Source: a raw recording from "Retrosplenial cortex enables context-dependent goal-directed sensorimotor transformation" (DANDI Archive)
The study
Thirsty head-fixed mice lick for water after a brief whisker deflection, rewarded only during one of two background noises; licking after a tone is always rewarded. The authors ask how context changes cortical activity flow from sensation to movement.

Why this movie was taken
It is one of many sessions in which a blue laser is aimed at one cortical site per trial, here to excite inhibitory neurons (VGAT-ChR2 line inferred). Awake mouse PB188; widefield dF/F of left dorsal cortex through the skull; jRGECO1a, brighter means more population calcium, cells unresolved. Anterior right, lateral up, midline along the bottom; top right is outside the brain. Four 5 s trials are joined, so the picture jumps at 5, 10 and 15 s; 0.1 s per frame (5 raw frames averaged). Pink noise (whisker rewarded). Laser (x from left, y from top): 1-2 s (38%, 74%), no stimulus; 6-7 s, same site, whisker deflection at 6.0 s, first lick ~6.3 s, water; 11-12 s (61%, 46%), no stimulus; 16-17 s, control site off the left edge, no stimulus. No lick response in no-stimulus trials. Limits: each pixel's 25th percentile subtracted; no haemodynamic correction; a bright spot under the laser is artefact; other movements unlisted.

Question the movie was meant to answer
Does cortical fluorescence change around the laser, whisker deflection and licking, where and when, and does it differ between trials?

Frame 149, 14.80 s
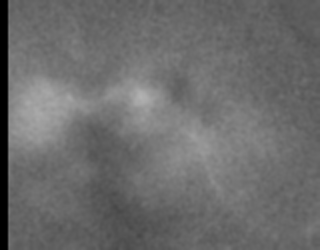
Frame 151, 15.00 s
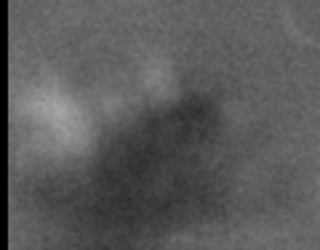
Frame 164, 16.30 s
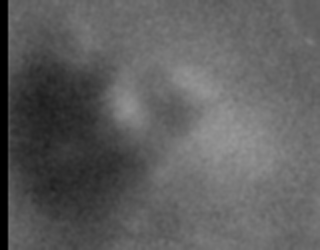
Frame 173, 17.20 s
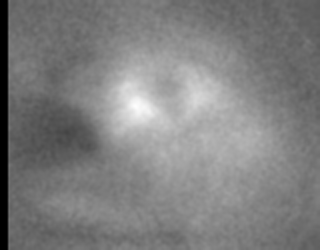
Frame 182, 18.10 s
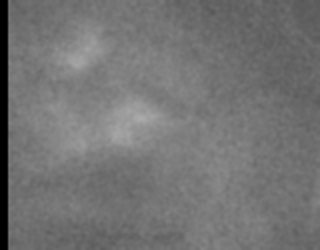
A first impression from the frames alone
The control site is not neutral: a bounded posterior trough with a barrel burst at its edge. Seen: visual cortex is low for most of the 1 s control pulse, with a sharp anterior border at 17.0 s, while barrel cortex next to it rises from about 16.8 s, during the light, into one of the strongest bursts in the movie. Inference: light may spill from off the edge onto ChR2-bearing neurons. Losing visual output might release barrel cortex through reduced cross-area inhibition, or spontaneous whisking could explain the burst. If it is general, control-site comparisons would underestimate or distort effects elsewhere.

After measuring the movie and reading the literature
Visual cortex dims when control light is on
In three of three no-stimulus control trials, one in each of three mice, a laser aimed beside the brain as a harmless control was accompanied by a drop in visual-cortex activity; whether the light caused it is untested, and the burst in the neighbouring whisker area did not repeat.

The deciding comparisons, laser-free trials from the same sessions and the off-brain beam in ChR2-free mice, are not in these movies, so what follows is a repeated association, not a proven effect of light.

A blue beam aimed just off the brain serves here as a do-nothing control. With that light on and no stimulus, visual cortex falls from +1.6 to -1.9% and stays mostly low until just after light-off. The fall takes about 0.2 s, too fast for blood flow; it is absent outside the brain and unclipped. It comes in several dips, and its front is sharp only late.

It repeats in 3 of 3 no-stimulus control trials, one per mouse, and in 4 of 5 no-stimulus trials with light on cortex. It is missing or small in the 3 control trials with a stimulus and licking, where movement activity may cover it. Visual cortex also wanders without any laser: in a light-free session of one mouse, 7.6% of windows fall as far as in the main trial. One trial alone is therefore unconvincing; three mice together are unlikely by chance (about 0.1% of random draws), but these windows overlap and come from a single session.

The cause is open. Spill onto inhibitory neurons (32%) fits the spot's position and the known spread of inactivation. It fits less well with a trough that is not deepest at the edge and that recovers mid-light. A trigger shared by light positions, such as seeing the flashes or hearing the mirrors (38%), fits the close match in time course with a trial lit some 3 mm away (r = 0.94). But that pair was picked afterwards, and other no-stimulus pairs do not match. Off-target light in print mainly excites visual cortex, and dim ambient light removes it. Spontaneous change or trial selection (25%) remains possible.

The barrel burst is real but ordinary. It peaks 0.3 s after light-off, does not repeat with that timing in the other two control trials, and rises and falls with visual cortex rather than against it. Release of barrel cortex by lost visual output is not supported.

The source paper calls off-brain trials non-stimulated and uses them as baseline; passages read report no visual drop. The nearest paper, PMC11543908, shows laser light exciting visual cortex off-target. What remains new is the opposite sign with the beam off the brain.

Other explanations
(1) Light spill onto ChR2-bearing inhibitory neurons, about 32%. For: the control spot adjoins visual cortex; controls darken mainly posteriorly; inactivation spreads beyond the light and rebounds (PMC6892606); the probably ChR2-free mouse lacks a sustained drop (but had no off-brain beam). Against, weakly: depth is not greatest at the edge (-2.3 at x5%, -3.8 at 17-21% in main; flat in the others); mid-light recoveries; no photo-artefact at the edge, but its visible radius is only about 0.6 mm; the 3 stimulus-plus-lick control trials lack a comparable trough, perhaps masked by movement activity.
(2) Spontaneous state or trial selection, about 25%. For: one control-size drop is not rare; 7.6% of windows in the light-free session of the same mouse fall by 3.5 or more, 2.2% by 5 or more, with troughs unrelated to events; only 3 control trials. Against: repetition at light onset in 3 mice. The only light-free no-stimulus trial rose 1.7, from an already low level.
(3) Imaging artefact, haemodynamics, clipping, under 5%: fast, flat outside the brain, frames interleaved with pulses.
(4) Barrel burst released by visual loss, under 10%: 0 of 2 repeats with that timing (PB187 has a lateral patch 0.3 s after onset; PB189 none) and the two traces correlate positively. Whisking, arousal or rebound are simpler; no whisker video.

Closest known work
Nearest: PMC11543908 (passages read). 473/594/637 nm laser light in opsin-free mouse cortex drives contralateral visual cortex; 20 lux abolishes the blue and orange effect. Same: laser light reaching visual cortex off-target. Differs: excitation, fibre in brain, darkness, spikes. Left as new: a drop, with the beam off the brain, in a behaving VGAT-ChR2-type mouse.
PMC4686123 (passages read): light from a brain fibre activates the retina and biases behaviour; no cortical imaging.
PMC6892606 (passages read): inactivation in VGAT-ChR2 mice spreads beyond the light, with rebound; supports spill; no off-brain control in passages read.
PMC8018737 (passages read): familiar gratings evoke 5 Hz rhythm and lower firing in V1; single cells, no laser flash.
PMC12894671 (passages read): 5 Hz bouts in visual and retrosplenial cortex, voltage imaging.
PMC6544434 (passages read): sounds suppress V1 in darkness, excite it in light.
PMC13313688 (source, passages read): same dataset; effect not reported.

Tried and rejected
Could processing make it? Subtracting one fixed 25th percentile per pixel cannot create a change in time. Floor clipping is absent in the main control trial but hits PB189 and PB187, so their depths are underestimates. Averaging to 0.1 s puts the limit at 5 Hz, so the dips may be aliased and no frequency is claimed. Excerpting could: four chosen trials per movie, few controls. Widefield light pools layers, so cell types are unknown.
Other checks: border shape between mice overlaps only 0.28-0.46, no shared outline claimed; the first fixed-threshold overlap was invalid. Auditory-area spot at onset: not consistent across controls. Early-step test alone: main p about 0.005, PB187 0.03, PB189 0.13. Pooled null including the light-free session: single control trials p about 0.04, 0.05, 0.01. Waveform match across mice: none in the controls.

